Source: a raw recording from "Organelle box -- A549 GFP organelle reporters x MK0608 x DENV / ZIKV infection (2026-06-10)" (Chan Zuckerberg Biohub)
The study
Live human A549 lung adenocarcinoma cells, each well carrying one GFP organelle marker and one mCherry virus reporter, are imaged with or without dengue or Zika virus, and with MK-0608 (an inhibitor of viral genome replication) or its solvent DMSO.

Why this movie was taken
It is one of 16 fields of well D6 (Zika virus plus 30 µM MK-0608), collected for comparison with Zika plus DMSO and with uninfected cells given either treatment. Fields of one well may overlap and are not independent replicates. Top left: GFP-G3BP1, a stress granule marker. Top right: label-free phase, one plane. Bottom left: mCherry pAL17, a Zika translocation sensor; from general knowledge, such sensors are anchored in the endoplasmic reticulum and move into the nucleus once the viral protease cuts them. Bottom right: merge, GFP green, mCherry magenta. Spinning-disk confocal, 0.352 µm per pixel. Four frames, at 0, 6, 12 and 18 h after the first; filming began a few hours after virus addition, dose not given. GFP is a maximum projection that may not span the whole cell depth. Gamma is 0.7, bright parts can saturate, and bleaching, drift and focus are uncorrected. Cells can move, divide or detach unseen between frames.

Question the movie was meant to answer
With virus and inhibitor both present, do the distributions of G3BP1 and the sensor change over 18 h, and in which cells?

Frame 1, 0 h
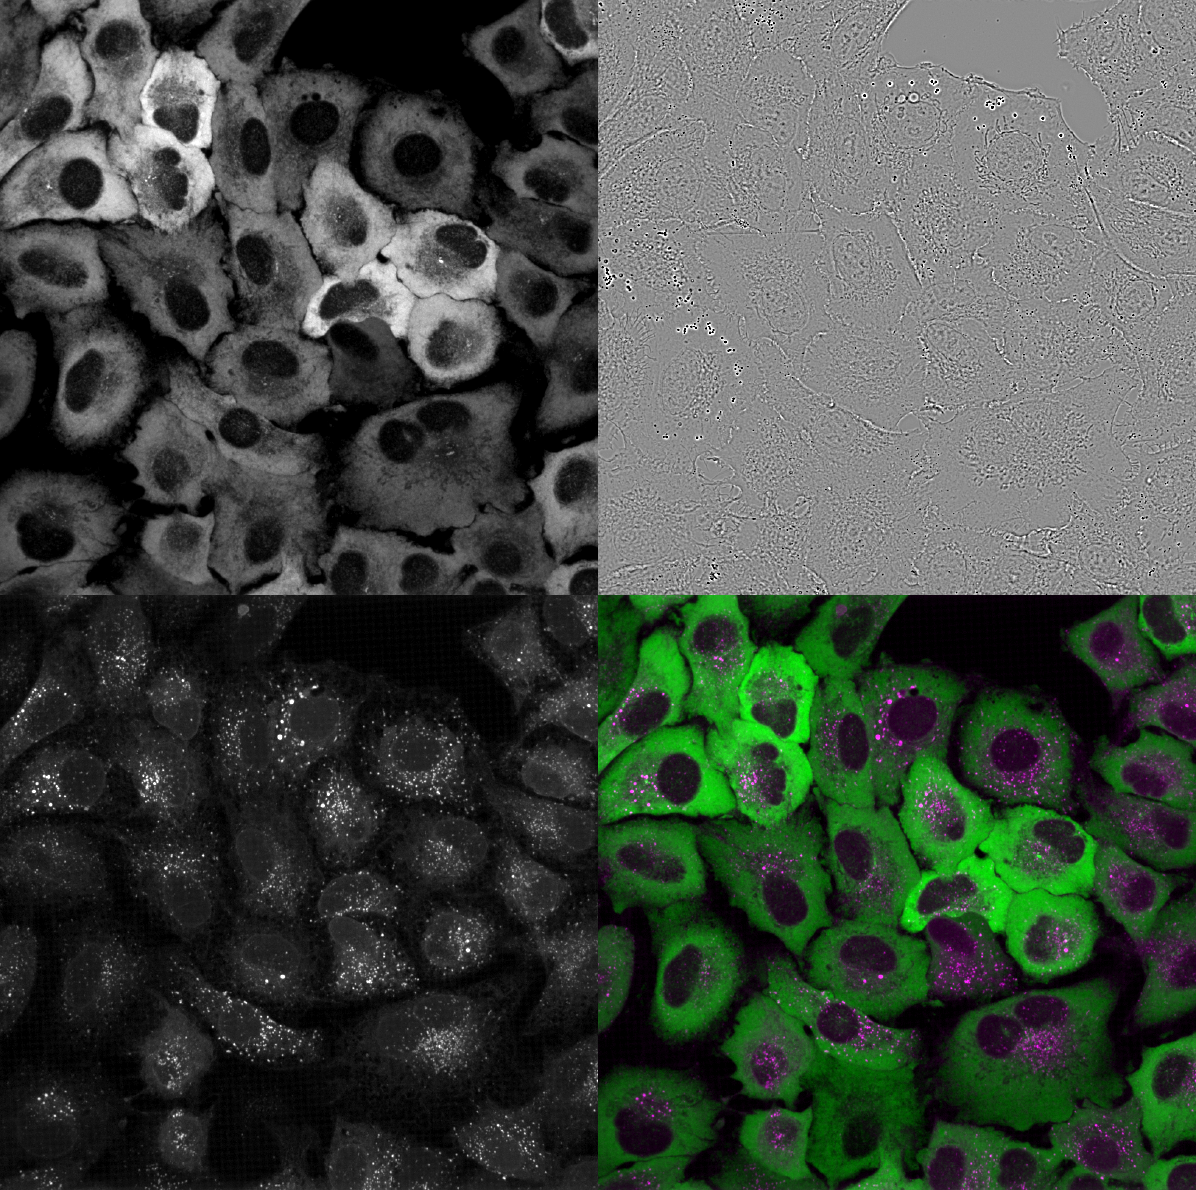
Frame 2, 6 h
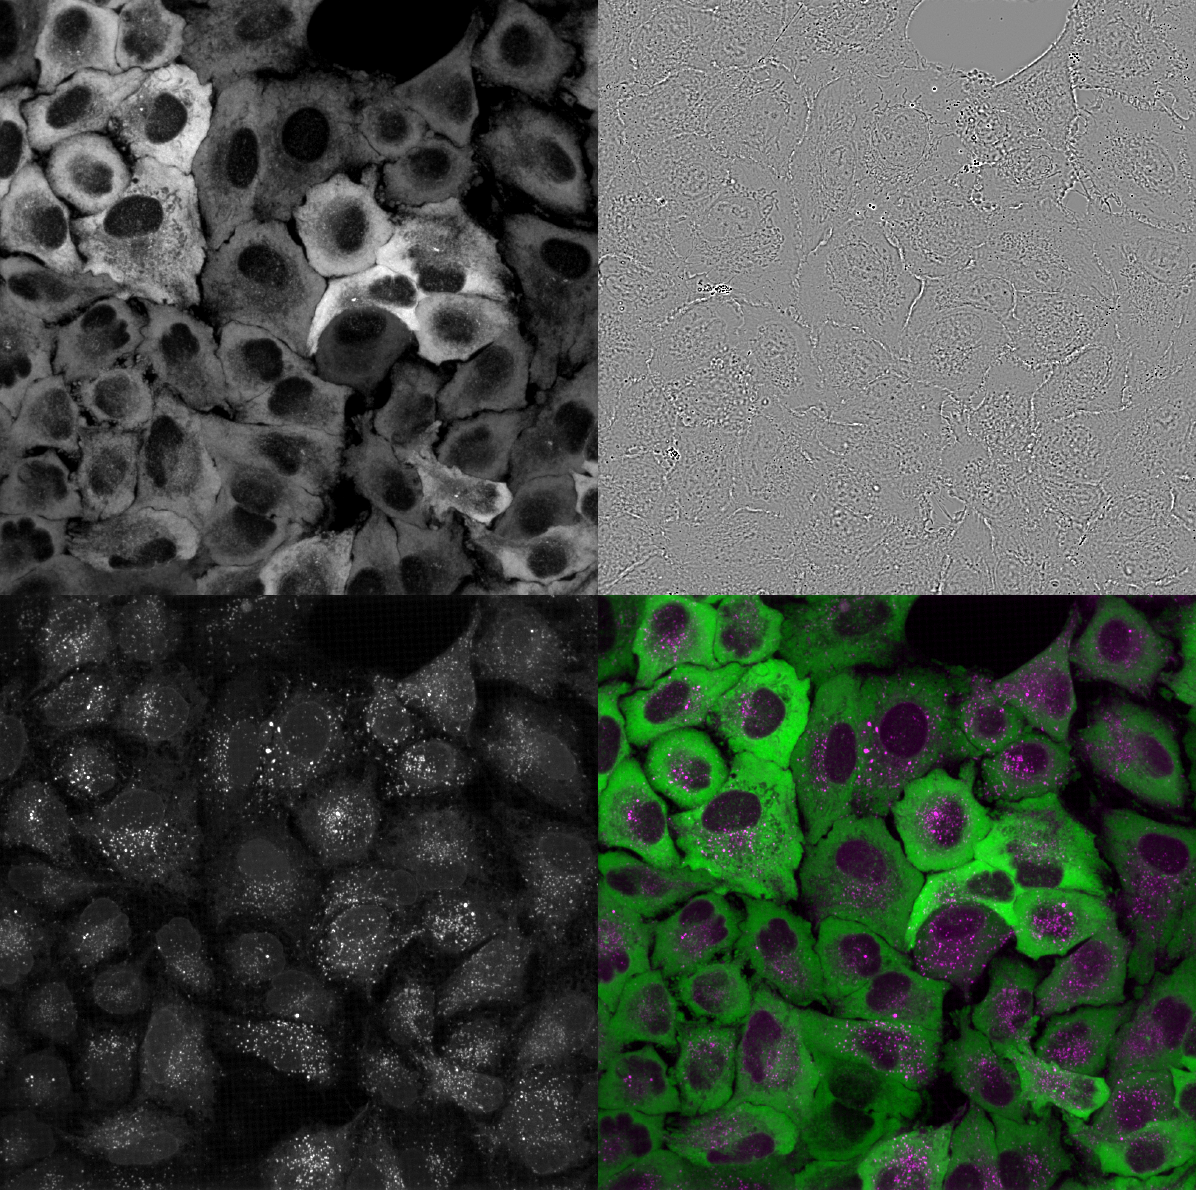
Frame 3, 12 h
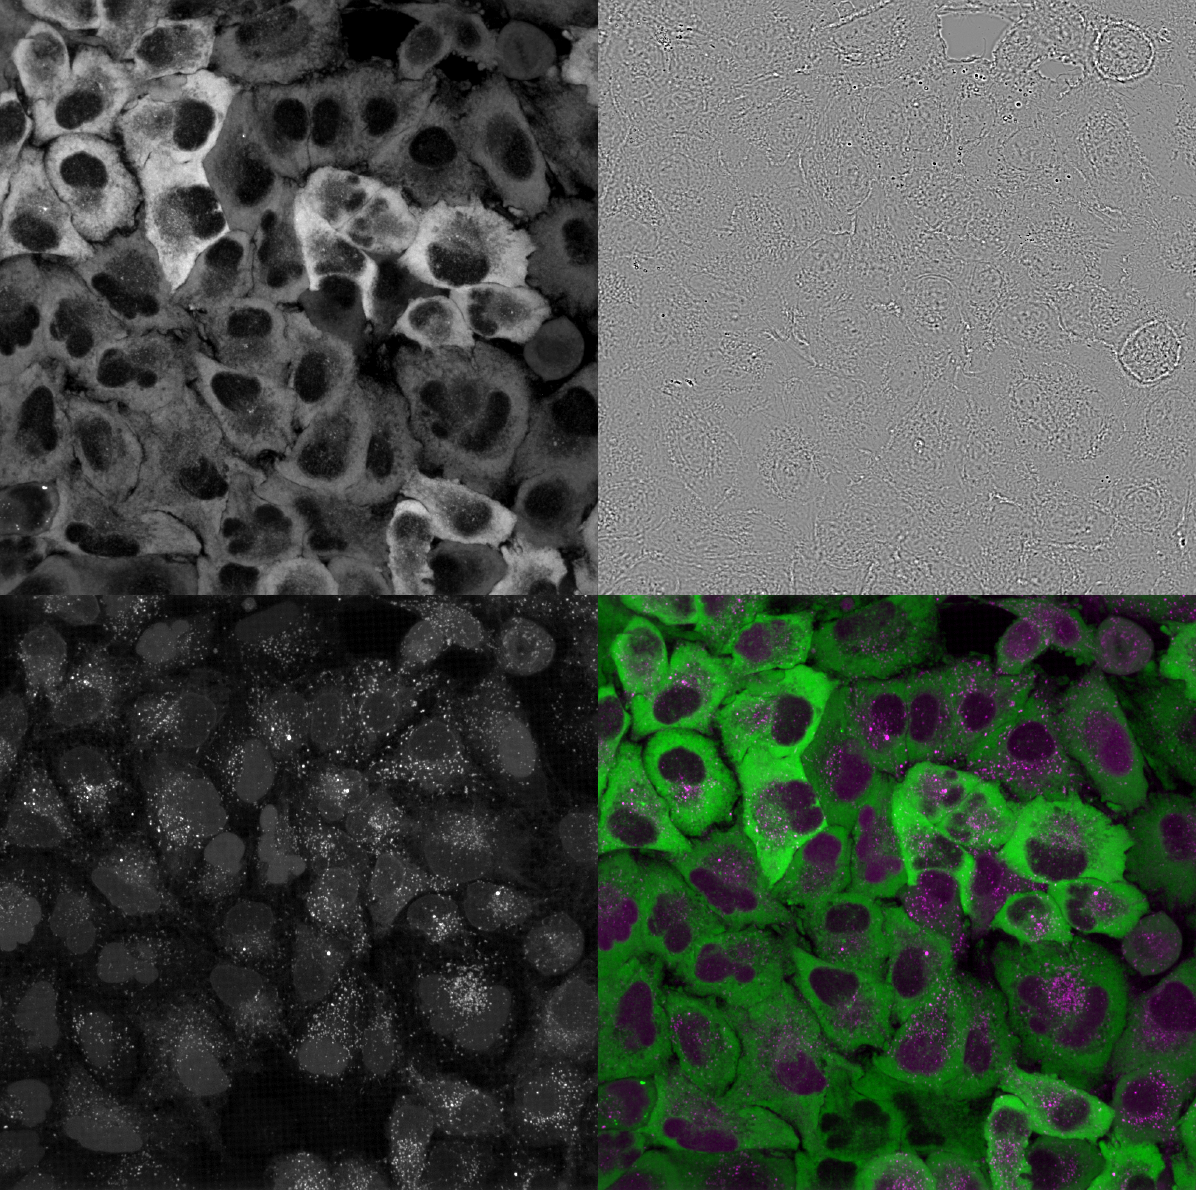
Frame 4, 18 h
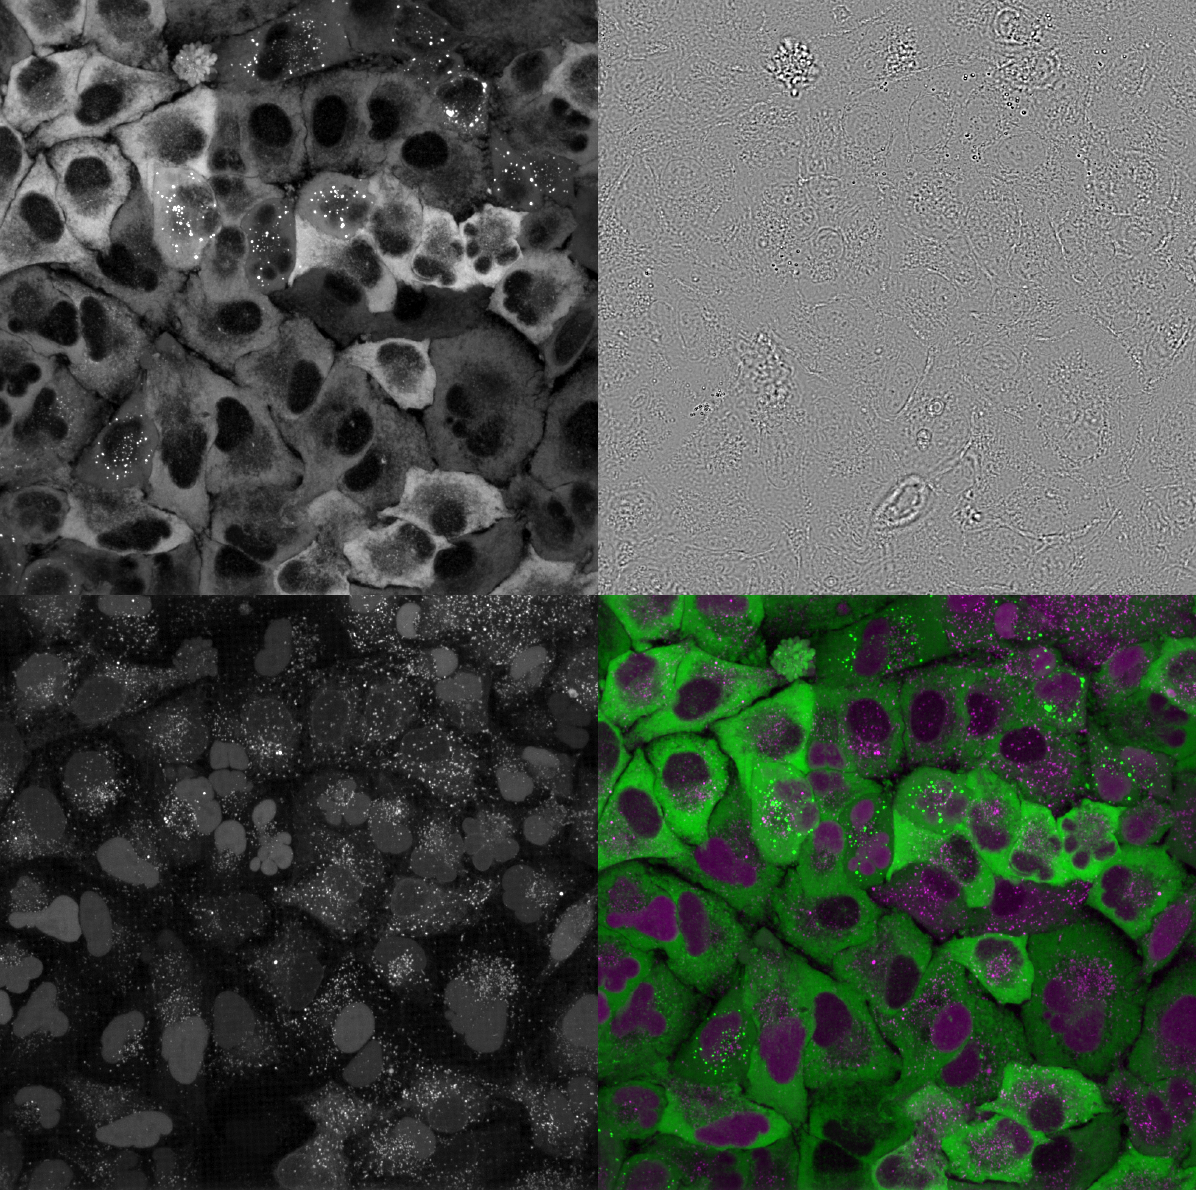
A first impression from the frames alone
G3BP1 condenses in an all-or-none way in scattered cells, late and despite the polymerase inhibitor. Seen: at 12 h G3BP1 is dispersed in nearly every cell. At 18 h about ten cells hold many round foci, while touching neighbours stay smooth and few cells look intermediate. Background from the notes: uninfected wells, with or without MK-0608, lack such foci, and Zika-DMSO fields show them earlier and in more cells. Inference: residual viral RNA crosses a cell-intrinsic threshold that flips a switch, with the inhibitor delaying the crossing. Alternatively, foci assemble and dissolve repeatedly, and a six-hour interval catches only the cells that are 'on'.

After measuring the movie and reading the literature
G3BP1 granules appear in scattered Zika-exposed cells
In one field of Zika-exposed lung cells given a replication inhibitor, 11 of 68 scored cell territories (about 9-10 cells) held many bright G3BP1 granules at 18 hours, mostly where the virus sensor was strongest in the nucleus, although 9 of the 17 territories with the strongest sensor signal held few or none.

G3BP1 granules signal that a cell has shut down or degraded its messenger RNA, often after sensing viral double-stranded RNA. What cannot be tested here comes first: nothing in these movies reports viral RNA, p-eIF2alpha or RNase L, frames are six hours apart, each condition is one well, and the uninfected-DMSO control was not opened. The trigger, threshold and granule type remain inference.

The observation holds. At 18 h, 11 of 68 scored territories (about 9-10 cells after two doubtful assignments) hold 9-36 round foci; 51 hold 0-2 and six hold 3-6. At 12 h only one edge cell shows a few. 'All-or-none' is better stated as few intermediates.

Such cells recur in 2 of 2 further fields of the well and, more often and from 6 h, in the one Zika-DMSO field. I saw none in 2 of 2 uninfected MK-0608 fields, one scored by eye only. In the two repeat D6 fields the whole-field spot count barely rises, and one has a many-focus object from 6 h, so the delay is suggestive, not replicated.

Foci go with the virus sensor, imperfectly. In the main field 8 of 17 top-quartile territories have foci against 3 of 51 below (AUC 0.87). A cruder segmentation gives AUC 0.72-0.76 in D6, significant in one of three fields, and 0.27-0.70 across Zika-DMSO frames. Nine of 17 top-quartile territories lack foci, and one foci cell elsewhere shows almost no sensor. Nuclear signal above 0.15 also occurs in uninfected wells, so sensor level alone does not define infection.

The first reader's switch is therefore partly supported: association with infection is seen, a cell-intrinsic threshold is not. Any fast transition sampled every six hours looks bimodal. Cycling is less likely, because about eight foci cells in the DMSO field, matched by eye, still hold foci six hours later, but it is not excluded.

Could projection or processing make this? Not the foci: they stay inside cell outlines beside smooth neighbours. A maximum projection of limited depth can miss foci outside it or assign them to an overlapping cell, so negatives and counts are uncertain; reduced size and gamma limit sizing and intermediates. The four-frame excerpt can create the apparent abruptness.

The nearest paper opened, PMC10830107, reports granules in 10% of Zika-infected A549 at 24 h, nearly all p-eIF2alpha positive. The p-eIF2alpha response in Zika-infected A549 is PKR-dependent and late (PMC10653888). What remains new is the live combination with MK-0608 and a sensor: a new instance of a known, heterogeneous response.

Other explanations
1. Repeated assembly and dissolution, only 'on' cells caught: about 10-15%. Needed test, frequent imaging, is unavailable. Against: in the one Zika-DMSO field roughly eight foci cells at 12 h, matched by eye from position and shape, hold foci at 18 h; not a systematic track, and cycling between frames is possible. In the MK-0608 movie persistence cannot be tested, since most foci appear in the last frame.
2. MK-0608 toxicity alone: under 5%. Against: 0 of 2 uninfected MK-0608 fields, one well; and the single Zika-DMSO field has more foci.
3. Spontaneous granules from GFP-G3BP1 overexpression: under 5%. Against: foci occur in dim cells, brightest cells are mostly smooth.
4. Imaging or display artefact: under 2%. Against: foci confined within outlines beside smooth touching neighbours.
5. Bystander granules: about 10%. For: some foci cells have moderate, low or no sensor signal. Against: the overall sensor association.
Granule type: small round foci and published wild-type A549 behaviour after dsRNA favour RNase L-dependent bodies; perinuclear clumps and p-eIF2alpha-positive granules reported in Zika-infected A549 favour stress granules. Not decidable with one marker.

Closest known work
Nearest: PMC10830107 (passages opened). In A549 infected with Zika, 10% of infected cells contain stress granules at 24 h, nearly all p-eIF2alpha positive. Same: a minority of Zika-infected A549 with G3BP1 granules at a similar time. Different: fixed cells, no polymerase inhibitor in the passages read; the A549 genotype of that panel was not clear from them.
PMC10653888 (passages opened): Zika in A549 raises p-eIF2alpha after 12 h, peak 24 h, PKR dependent. No granules or MK-0608 in the passages found.
PMC7008361 (passages opened): small round RNase L-dependent bodies after dsRNA lipofection.
PMC8177694 (passages opened): dengue-positive A549 cells split in RNase L activation; mRNA readout.
PMC6613768 (passages opened): 1-25% of untreated Zika-infected cells with granules, depending on marker.
PMC8976915 (abstract only): paracrine granules in bystanders, another virus.
Oscillating granules in hepatitis C infection: recalled from memory; searches did not return it.
Left as new: only the live combination of G3BP1, a protease sensor and MK-0608 in one field set.

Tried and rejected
Difference-of-Gaussians spot count: dominated by edges and grain, replaced by a local-contrast detector, which has a background floor and misses some saturated clumps. Automatic mCherry segmentation sometimes outlines puncta clouds, splits or merges nuclei and misses sensor-dim cells; hand seeds were used for the main frame. The >0.15 sensor cut is rejected as an infection call because uninfected wells also have such objects. In the main movie they go 0, 0, 0, 13 over time, but this is not used as proof of order. Clustering of foci cells: not significant. Phase: no general rounding of foci cells by eye.
Not run, no calls left: spot count in field_0_1_002000, uninfected DMSO, statistics without nos. 26 and 19/20, per-cell tracking from 12 to 18 h.

